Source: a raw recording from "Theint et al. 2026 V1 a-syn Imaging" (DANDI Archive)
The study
Lewy body dementias involve alpha-synuclein aggregates in cortical neurons and impaired visual perception. The authors inject primary visual cortex (V1) of Thy1-jRGECO1a mice with alpha-synuclein pre-formed fibrils, which seed aggregates, or a control solution, then image the awake mice through a cranial window over the following months.

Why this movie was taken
It is one of many recordings of spontaneous and visually evoked activity, not chosen for what it shows. Awake, head-fixed mouse 901, upper layers of V1, 2 months after injection; which injection is not stated. Left: two-photon fluorescence of the red calcium indicator jRGECO1a, brighter when neurons and their processes fire; it does not report aggregates. Right: same field, dF/F above each pixel's 30th percentile, black 0% to white +65%; faint flickering grain is photon noise. By protocol, gratings in one of 8 directions appear for 1 s, then 3 s of gray screen; onsets and directions are not in the file. 150 frames, 0.4 s apart (4 raw frames averaged), 0 to 59.6 s; 1.1 µm per pixel. Frames are rigidly aligned and smoothed; motion in depth and bleaching are uncorrected. Orientation may be rotated or mirrored.

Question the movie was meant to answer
What activity, if any, do neurons and processes in this field show while gratings are presented, where and when?

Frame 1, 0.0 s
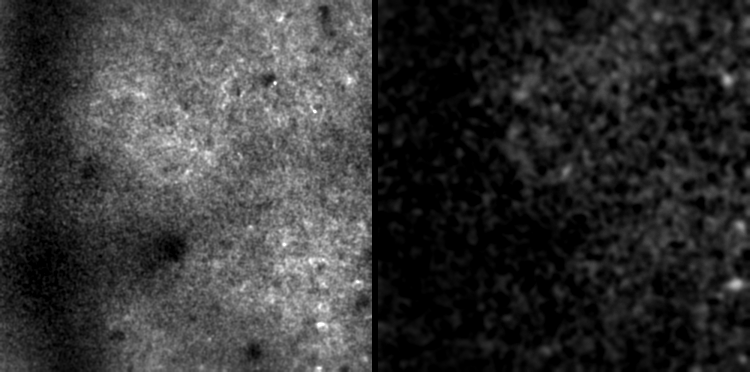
This is the upper part of primary visual cortex in an awake mouse, where the dendrites, axons and some cell bodies of excitatory neurons mingle as neuropil. Thy1 drives jRGECO1a mainly in pyramidal cells, so a burst of spikes, which opens voltage-gated calcium channels, brightens the indicator within a fraction of a second; once firing stops it fades quickly, with a half-decay of 0.11–0.18 s in V1 of four such mouse lines (PMC6181368). In healthy mouse V1, many such cells prefer particular grating directions, and neighbours often differ, so a grating should recruit a scattered subset. The recording tests how this tissue responds two months after an injection, but neither the injection type nor any aggregate can be read from it.

Here labelled tissue forms a fine, textured mat with bright puncta, probably dendrites or axonal swellings cut in cross-section, or indicator trapped in lysosomes, which is known in these mice (PMC6181368). A few small rings away from the dark band look like cell bodies. The broad dark band along one edge is probably the shadow of a surface vessel, and the compact dark patches are probably vessels too; weak signal there does not mean silent neurons. Activity is sparse: a few small spots rise above the grain, mostly on the side away from the band, without a coordinated neuropil response. One frame cannot tell whether they are evoked or spontaneous.

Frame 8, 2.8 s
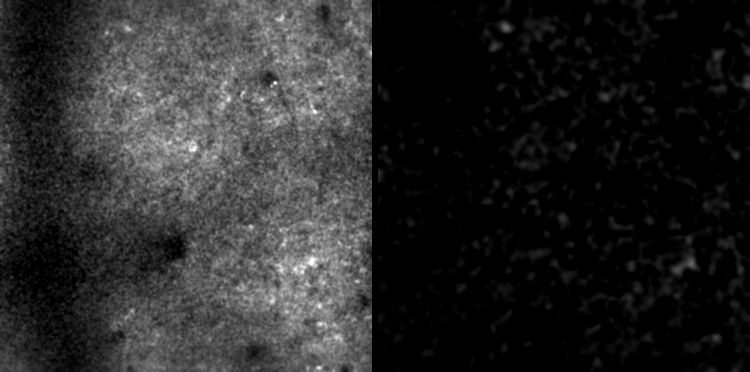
The network moves from a brief, broadly shared rise in activity to near quiet, while individual neurons fire at different moments within it. Neuropil dF/F climbs across most of the field until 0.8 s, then falls close to baseline by 2.4 s and stays low. This probably reflects many axons and dendrites being active together, driven by a grating or by a change in arousal; without stimulus onsets these cannot be separated. The rise reaches even into the vessel shadow, so out-of-focus fluorescence or stray screen light may add to it.

Against this background, two cells near the margin away from the vessel shadow are active at 0.4 s. At 1.2 s, just as the neuropil falls, two widely separated somata switch on together, one beside the shadow and one along another margin. Both hold about 50% above rest through 1.6 s, roughly halve by 2.0 s and are nearly at rest by 2.8 s. Since the indicator itself fades within a few tenths of a second, a response this long probably means firing that lasts for much of it. Several active cells have bright rims and dark centres, consistent with cytoplasmic indicator around a nucleus.

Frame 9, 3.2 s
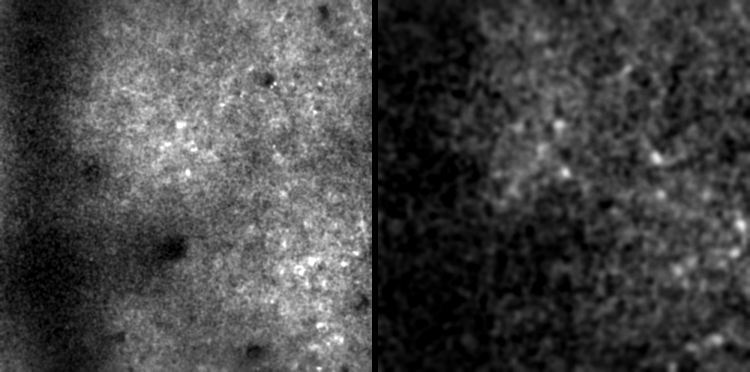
A second wave of activity begins: neuropil that was nearly silent at 2.8 s brightens within one 0.4 s frame across most of the well-labelled tissue, together with a scattered set of compact sources. Three of these lie near the centre of the field, two of them standing out in raw fluorescence as well, and others flank the margin away from the vessel shadow. Such a fast rise fits near-synchronous spiking that lets calcium into many neurons and processes. One source has a thin, curved extension that brightens with it, probably a small soma or thick dendrite with an attached process.

The shared rise points to common input, from a grating or an arousal change. It starts about 2.8 s after the first wave began, sooner than the 4 s between gratings, so the two are unlikely both to be onset responses; one could follow grating offset or be spontaneous. This wave barely lifts the vessel shadow, unlike the one at 0.8 s, and static puncta and vessels keep their contrast, so it looks like local tissue activity rather than stray light or movement in depth.

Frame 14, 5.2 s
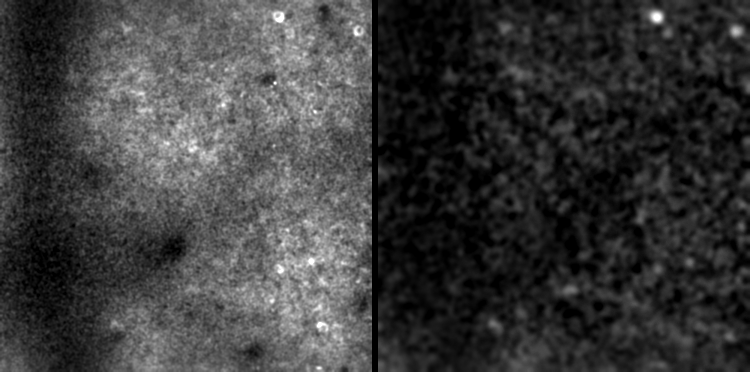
The shared wave breaks up into a relay of brief single-cell responses and then rises again in full, so these neurons share a common drive without simply following it. Neuropil activity declines unevenly to about 6% dF/F by 4.4 s, climbs back to 10% at 4.8 s, as high as at 3.2 s, and falls again by 5.2 s. Meanwhile a soma in the corner away from the vessel shadow starts at 3.6 s, peaks at 4.0 s and is near baseline by 5.2 s, though its resting indicator still outlines it as a ring. A compact source nearer the shadow peaks at 4.4 s. At 5.2 s two ring-shaped somata along another margin become active, the brighter one within a single frame, and the soma beside the shadow begins to rise.

The 4.8 s rise comes 4.0 s after the one at 0.8 s, and both the brighter margin soma and the shadow-side soma come back 4.0 s after their start at 1.2 s. That spacing matches the grating cycle and points to visual drive, but two repeats are few and the onset itself is unknown. Responses between these times probably reflect other inputs or spontaneous firing.

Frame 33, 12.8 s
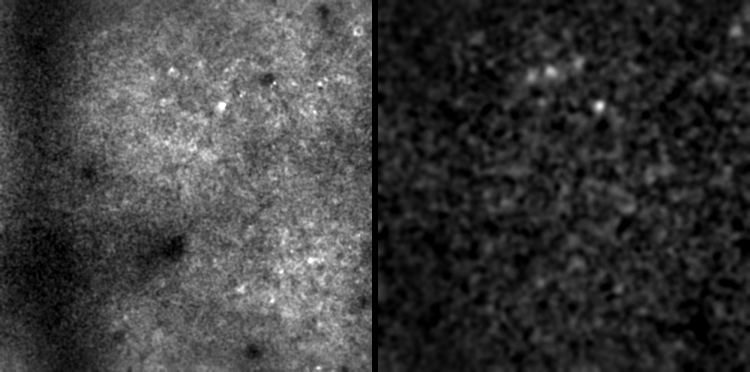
Small, changing sets of neurons and processes take turns, with moderate shared neuropil rises between quiet spells. Neuropil reaches about 8% dF/F at 9.2–9.6 s, is almost silent at 10.8 s and returns to 7% at 12.8 s. The soma beside the vessel shadow fires in three separate bursts, peaking at 5.6, 7.6 and 9.2 s, and the last fades by 10.8 s. Two cells in one corner are the most active at 8.4 s. The fainter ring-shaped soma of the 5.2 s pair is strongly active at 9.6–10.4 s and weak by 12.8 s.

At 11.6 s several beads align along the margin away from the shadow, and at 12.8 s three others form a row near a brighter compact source. Each row is probably one dendrite or axon crossing the plane, though separate neurites firing together would look similar.

The shadow-side soma and the brighter margin soma both start again at 9.2 s, exactly 8 s after they started together at 1.2 s and 4 s after they did so at 5.2 s. This third repeat makes grating-driven firing more likely, while the 7.6 s burst shows that the same cell also fires at other times. The neuropil rise at 12.8 s falls on the same 4 s schedule as those at 0.8 and 4.8 s.

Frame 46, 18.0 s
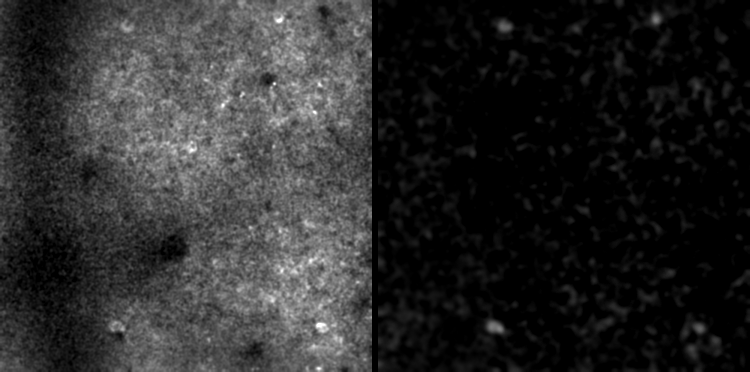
Individual neurons keep taking turns firing as shared neuropil activity rises and falls, reaching its lowest level of this interval at 18.0 s. Neuropil is still about 7% above rest at 13.2 and 14.0 s. The beaded row is already gone at 13.2 s, its three beads fading together as expected for one neurite, and the compact source beside it fades by 13.6 s. At 13.2 s the ring-shaped soma in the corner away from the vessel shadow is active, with the soma beside the shadow and a third cell toward another margin. A different cell dominates at 15.2 s. The brighter margin soma is strongly active at 17.2–17.6 s and has largely dimmed by 18.0 s.

The shadow-side soma has now started close to 1.2, 5.2, 9.2, 13.2 and 17.2 s, five times in step with the 4 s grating cycle, and the margin soma joined it at four of these. Such regularity makes a visual response the best explanation, although the grating onset and direction remain unknown. Neither cell is tied to it rigidly: responses vary in size, and the margin soma skips 13.2 s. Variable responses would fit changing grating directions.

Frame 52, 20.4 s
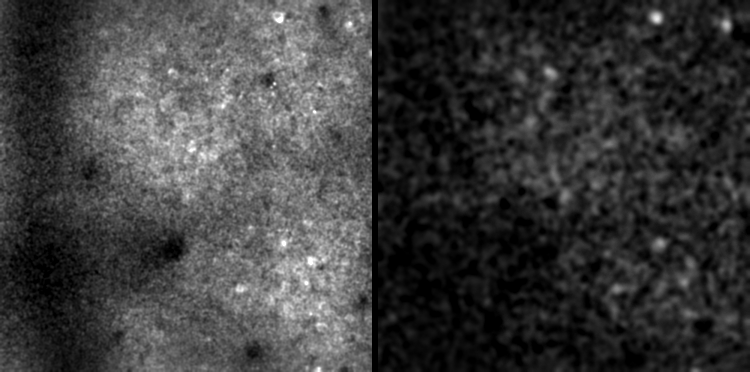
Shared activity returns after near silence, but the group of active cells changes almost every frame. The shadow-side soma and its partner in the far corner have gone quiet by 18.4 s, one frame after they were active, which this fast indicator allows if firing simply stops. At 18.8 s the neuropil brightens, most strongly in the central tissue and toward the margin where a ring-shaped corner soma also lights up. Several compact sources rise with it, then largely fade by 19.2 s. As the neuropil quiets at 19.6 s, a source near a dark patch flares and disappears. By 20.0 s the ring-shaped margin soma is strongly active, with a source close to the corner that is probably a neighbour of the earlier soma; both persist as diffuse neuropil activity climbs again at 20.4 s.

Common input probably raises the background while each neuron adds its own burst. The two rises, 1.6 s apart, cannot both be grating onsets. The margin soma fires here 2.4–2.8 s after its last start, outside the 4 s schedule it kept earlier, so it also responds to something other than the regular event.

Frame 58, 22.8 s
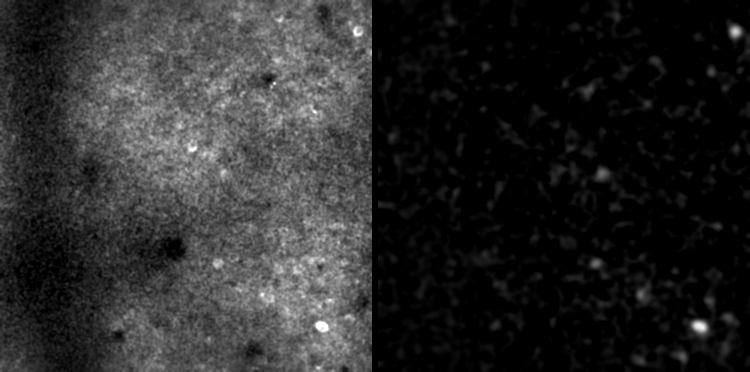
Neighbouring neurons fire in turn while the shared background stays raised, then drops to near silence, so local bursts ride on broad neuropil activity without being locked to it. The neuropil remains elevated from 20.4 s to about 22.0 s, with a local surge toward the margin away from the shadow at 21.6–22.0 s, then falls almost to baseline by 22.8 s. Two adjacent sources flash at 20.8 s and largely fade within a frame. The soma beside a dark patch nearer the shadow lasts longer, from 21.2 to 22.4 s.

Two adjacent ring-shaped somata swap at 21.6–22.0 s: one fades as the other flares, then dims at 22.4 s and flares again at 22.8 s, a second burst. In the opposite corner, a neighbour of the earlier source builds from 21.6 s, peaks at 22.4 s and is decaying. Such one-frame swaps are fast enough to be firing alone.

The shadow-side soma starts at 21.2 s, in step with its 4 s series, while the neuropil is already high at 20.8 s as on most earlier cycles. The prolonged rise through 22.0 s could be visual or arousal-driven.

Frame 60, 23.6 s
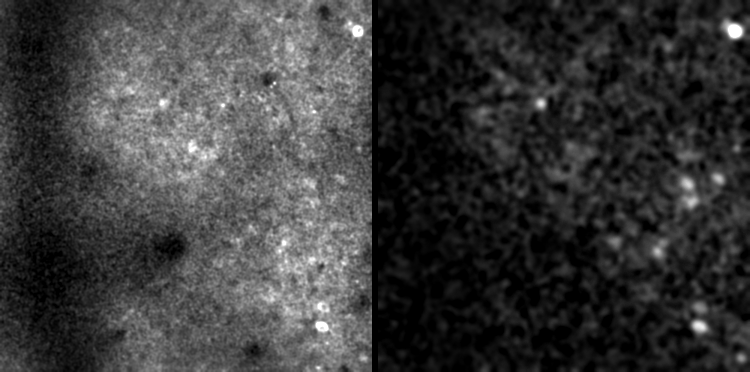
The network falls almost silent at 23.2 s, then fires together again within one 0.4 s frame. At 23.6 s neuropil brightens across the well-labelled tissue, and a scattered group of somata or thick processes joins it: a cluster of three toward the margin away from the vessel shadow, weaker sources nearby, and an isolated one in the central tissue. Common input, from a grating or arousal, probably recruits this subset. The rise comes 3.2–3.6 s after the one at 20.0–20.4 s and 1.2 s before the next point on the 4 s series, so it is probably not the regular event.

Of two somata in opposite corners, one drops almost to rest at 23.2 s and flares again at 23.6 s, while the other is still clearly active at 23.2 s and then doubles. Both rings stay visible throughout, so these are new bursts rather than cells leaving and re-entering the plane. A weaker neighbour of the first is now active alongside it; it lies on the opposite side of that soma from the earlier "swap" partner, which stays silent.

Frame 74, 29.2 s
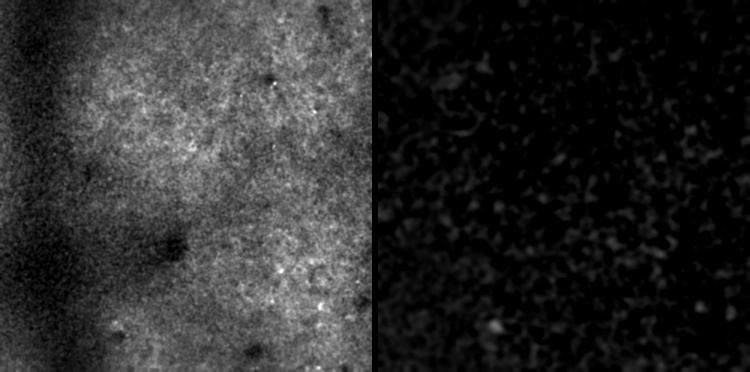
The shared burst collapses while single neurons keep firing, and further diffuse waves follow before the field goes almost silent. Neuropil is highest at 24.0 s, has fallen by 24.4 s as the cluster of three fades, and rises again at 24.8 s, 4.0 s after the 20.8 s peak. Near one corner, a soma and the neighbours on either side of it are still active at 24.4 s. At 25.2 s the ring-shaped margin soma fires, and the soma beside a dark patch near the shadow follows, strongest at 26.0 s. At 25.6 s a different corner neighbour is active while the corner soma is near baseline, and at 26.4 s that soma rises again. Separate central sources dominate at 26.4–26.8 and 27.2 s.

By 28.4 s neuropil has brightened again, most strongly away from the vessel shadow, with one clear source at the margin. This rise starts at 27.6 s and is over by 29.2 s, early for the 4 s series.

At 29.2 s the shadow-side soma is the clearest left, starting again on its own 4 s schedule (25.2, 29.2 s) even though the neuropil is quiet. Its response therefore does not depend on the broad wave, and a visual trigger remains its best explanation.

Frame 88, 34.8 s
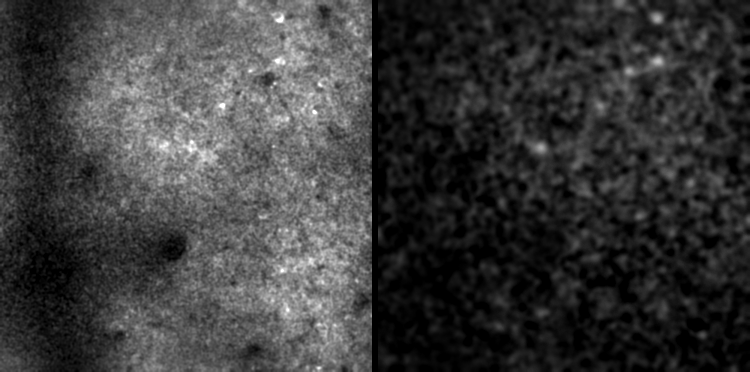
Single-cell bursts bridge a near-silent spell, then two diffuse waves about 2 s apart recruit different neurons. The soma beside the dark patch near the shadow keeps firing at 30.0 s while the neuropil is at its quietest. At 31.2 s two somata toward the corner away from the shadow fire strongly with almost no shared background, and by 32.0 s their calcium has largely cleared, as brief bursts would allow.

At 32.8 s neuropil brightens broadly with an adjacent pair of cells and a third source farther away. At 33.2 s these fade and the shadow-side soma returns with the ring-shaped margin soma; a neighbour of the pair is active by 34.0 s. The neuropil rises again at 34.8 s with a central source and two beads joined by a thin line, probably one neurite or a soma with its process.

Common input probably drives each wave, but both cannot be grating onsets. The first follows the established 4 s series, neuropil first and the shadow-side soma one frame later, so it is the better candidate for the grating-linked event. The 34.8 s wave could be a later part of the response, such as activity after grating offset, or spontaneous.

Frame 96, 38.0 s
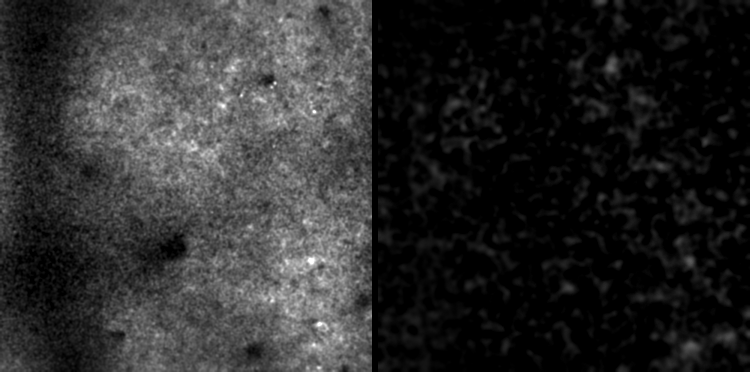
Two patterns overlap here: a fast relay of individual bursts, and a slower shared rise that peaks and then collapses. At 35.2 s several scattered cells fire while neuropil activity is confined mainly to one half of the field. By 36.0 s most have given way to others, including an intense source nearer the vessel shadow that has largely faded at 36.4 s. A soma at the field's edge starts at 36.4 s and stays active through 36.8 s, as neuropil brightens almost everywhere to about 11% dF/F, the strongest shared rise so far. By 37.6 s only a few sources stand out, and at 38.0 s these too have nearly cleared.

This peak comes 4.0 s after the 32.8 s rise and lands on the series that includes 0.8, 4.8, 12.8, 20.8 and 24.8 s, so a grating-linked drive is now well supported; the 34.8 s rise lies between these times and has another cause or is a later phase of the response. The shadow-side soma, which usually follows one frame later, responds only weakly at 37.6 s, so a strong neuropil wave does not guarantee a strong response from it.

In the corner away from the shadow, a soma's ring is visible at 36.0 s with little dF/F while its neighbour is clearly active, as independent firing would give.

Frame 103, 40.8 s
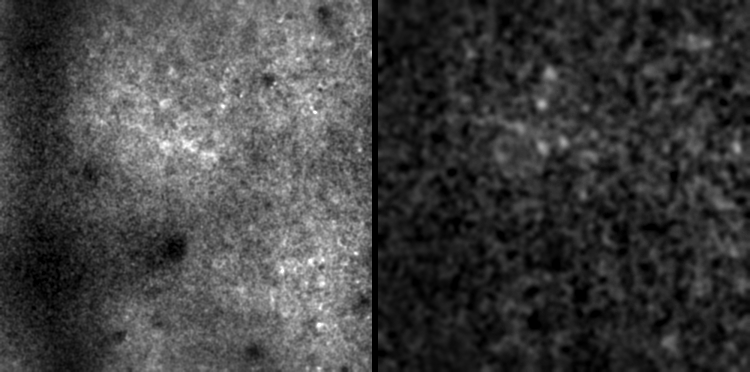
The network falls almost silent, apart from brief single-cell bursts, and then enters another broad shared rise. At 38.4 s one compact source toward the margin away from the vessel shadow dominates, and at 38.8 s another replaces it. Neuropil activity lifts weakly in about half the field at 39.2 s, a further cell flares at 39.6 s, and the field is quiet again by 40.0 s. Neuropil then brightens almost everywhere at 40.4 s and more strongly at 40.8 s, as expected if many axons and dendrites receive common input.

Within this wave, two central sources stay active across both frames. Below them, a beaded row keeps its middle site active while one end fades and the other brightens. It may be several neurites or small somata rather than one uniformly active dendrite. The row was visible before it brightened, so it did not simply drift into the plane.

The peak comes 4.0 s after the last one, on the series of 32.8 and 36.8 s. Regular common input at the grating period is therefore the best explanation, although the grating onset within each cycle is still unknown.

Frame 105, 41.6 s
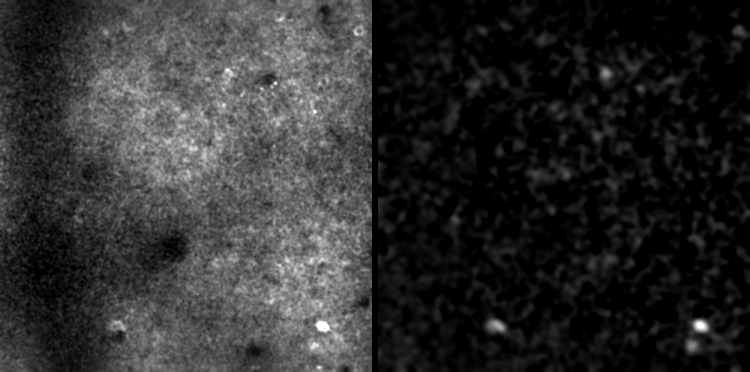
The shared wave collapses, and a few neurons then fire strongly against a nearly silent background. Neuropil dF/F drops by almost half within one 0.4 s frame, at 41.2 s, and the central sources fade with it. The soma beside a dark patch near the vessel shadow lights up in that same frame and is still active, slightly weaker, at 41.6 s. By then a soma near a corner away from the shadow is the most active cell, bright enough to fill its outline in raw fluorescence, with a weaker neighbour active beside it. That soma was already faintly visible, so a strong burst probably explains its rise.

The beaded row loses its raw outline within the same two frames; with an indicator that halves in under 0.2 s, an end to firing is enough to explain this. The order is the one seen on earlier cycles: neuropil peaks first, here at 40.8 s, and the shadow-side soma follows one frame later. That repeated sequence suggests that broad and single-cell responses answer the same regular event, probably the grating, with different delays or to different parts of it.

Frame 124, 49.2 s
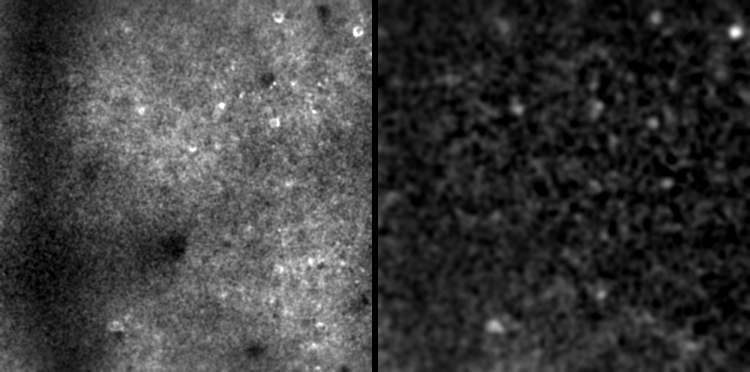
The network returns to rotating activity, in which one neuron fires for several seconds while others burst repeatedly. The field is silent at 42.0–42.4 s. Neuropil then rises unevenly at 42.8 s, more in the half opposite the 41.6 s sources, is nearly silent by 44.0 s, lifts at 44.8 s and is clearly raised at 48.8–49.2 s. The 44.8 and 48.8 s rises keep the 4 s series; the others fall between.

The corner soma that dominated at 41.6 s is back near rest at 42.0 s, then fires again at 42.8–44.0, 44.8, 45.6 and 46.4 s, with quiet frames between, so it produces a train of separate bursts rather than one slow decline. Different neighbours join at 42.8 and 44.4 s. A soma beside a vessel-like patch dominates at 46.8 s, two compact sources at 48.0 s, and a ring-shaped soma in another corner at 49.2 s.

The soma near the vessel shadow falls silent at 42.8–44.8 s, restarts at 45.2 s on its 4 s schedule, peaks at 46.4 s and rises again at 48.4–48.8 s without returning to rest. That is the longest activity seen in it so far and goes beyond a single grating-linked burst. Static puncta and vessels stay unchanged, so it is probably firing, not moving in and out of the plane.

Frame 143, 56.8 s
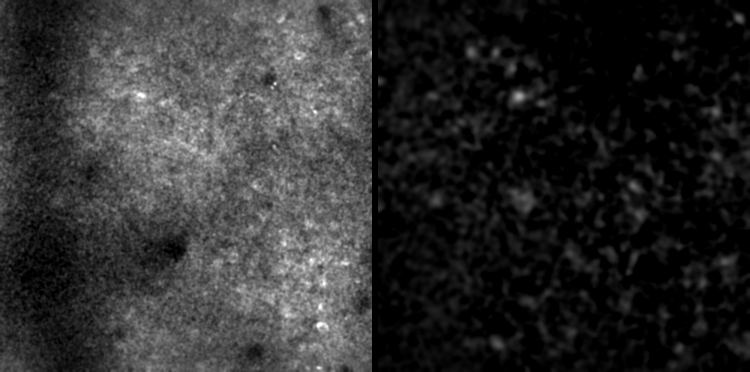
The network alternates between near silence and shared activity, and one soma gives a clear sign of repeated firing. Activity collapses across the field by 50.4 s, with only faint signal left in the corner soma that dominated at 49.2 s. At 51.2 s a cell beside a dark vessel-like patch fires strongly against a quiet background. Neuropil rises at 52.8 s, is nearly silent at 54.4–54.8 s, and brightens broadly at 55.2–55.6 s with a scattered set of somata, including a strong central one that has faded by 56.8 s.

A soma near the margin away from the vessel shadow fills its outline at 51.6 s, again at 53.6 s, and most strongly at 56.0 s after starting at 55.2 s. Its ring persists at 54.4 and 56.8 s with little dF/F, so repeated bursts with calcium clearance between them explain it better than drift. Its bursts about 2 s apart do not follow the grating cycle.

The soma beside the shadow does: it starts at 52.8–53.2 s and is quiet from 54.4 to 56.8 s, as the neuropil peak at 52.8 s also keeps the series. The 55.2–55.6 s rise falls between scheduled times. By 56.8 s activity is weak apart from a source nearer the shadow, so the next regular neuropil rise is faint.

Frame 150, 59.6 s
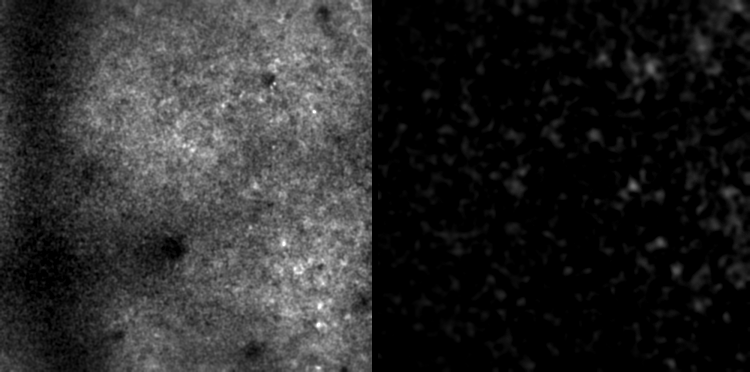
The recording ends as it ran, with brief bursts in small groups of neurons over a quiet background. At 57.2 s two adjacent ring-shaped somata at one margin become active. By 57.6 s one has faded while the other is still firing, and near the corner away from the vessel shadow a soma and its neighbours are active, the neighbours more strongly. The soma beside the shadow fires at 57.6 s together with a short row of sources at its side, probably a neurite or adjacent cells. By 58.4 s these have mostly faded and two separate central sources are active.

The corner soma's ring persists at 58.4 s with little dF/F, and it is the clearest source at 58.8 s, so it probably fired again. At 59.2 s it fades as the whole field goes silent, which this fast indicator allows if firing stops.

The margin and shadow-side somata start at 57.2–57.6 s, on the 4 s schedule they kept earlier, although both the shadow-side response and the neuropil at 56.8 s are weak. Weak neuropil activity returns at 59.6 s, mainly away from the vessel shadow; it does not fall on that schedule.

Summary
In upper V1, pyramidal neurons spike in brief bursts. Calcium enters and brightens jRGECO1a in somata and processes; the signal halves within about 0.2 s of firing in such mice (PMC6181368), so one-frame collapses can be real. Two kinds of activity overlapped. Diffuse neuropil rises, probably many axons and dendrites sharing input, recurred throughout, up to about 11% dF/F. Many kept a 4.0 s beat: 0.8, 4.8, 12.8, 16.8, 20.8, 24.8, 32.8, 36.8, 40.8, 44.8, 48.8 and 52.8 s. Others fell between, as at 3.2, 23.6, 34.8 and 55.6 s. Small, changing sets of somata and neurites fired within these rises and also between them.

A soma beside the vessel shadow started within 0.4 s of 1.2 s and then every 4 s, in essentially all 15 cycles, and was active longest from 45.2 to 50.0 s. A corner soma instead fired trains of separate bursts (41.6–46.8 s). Static puncta and vessels stayed stable, so depth shifts explain little. Neither the injection type nor any aggregate can be inferred.

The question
Largely answered. The field shows sparse bursts in scattered somata and neurites, plus intermittent shared neuropil rises, mostly in well-labelled tissue away from the vessel shadow. Part of this is very probably grating-driven: about 20% of the variance of the field signal lies at 4.0 s, in phase from start to end, and 21 of 155 active sites follow that period, against none or one at other periods tested. The same mouse facing a black screen at the same age shows no such rhythm, whereas three other mice viewing gratings do. Typically neuropil peaks first, selected somata follow 0.4 s later, and the field dips 1.6–2.0 s after the peak.

Grating onset within the cycle, and the directions, are missing, so onset and offset responses cannot be separated. The regular rise also lifts the vessel shadow, so stray screen light or out-of-focus signal may add to the diffuse part, but not to the single-cell responses.

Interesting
1. The shadow-side soma responded in nearly every cycle, with varying strength, although directions should change between trials. It may be broadly tuned, or follow grating onset or offset, or an arousal response to it. Confident of the timing, unsure of the cause. Test: align its trace to stimulus onset and direction, with pupil and running.

2. Somata can burst with little shared neuropil activity (31.2 s, 41.6 s, 51.2 s). Local neurons may be only loosely coupled to the input that fills the neuropil. Moderately sure of the dissociation. Test: correlate soma and neuropil traces around stimulus onset, across control and fibril-injected mice.

3. One corner soma and its neighbours were repeatedly active, sometimes together (23.6, 57.6 s) and sometimes in turn (21.6–25.6 s). They could share input or preference, or simply be a denser cluster of visible cells. Low confidence. Test: compare pairwise correlations and tuning with distance, after removing neuropil contamination.

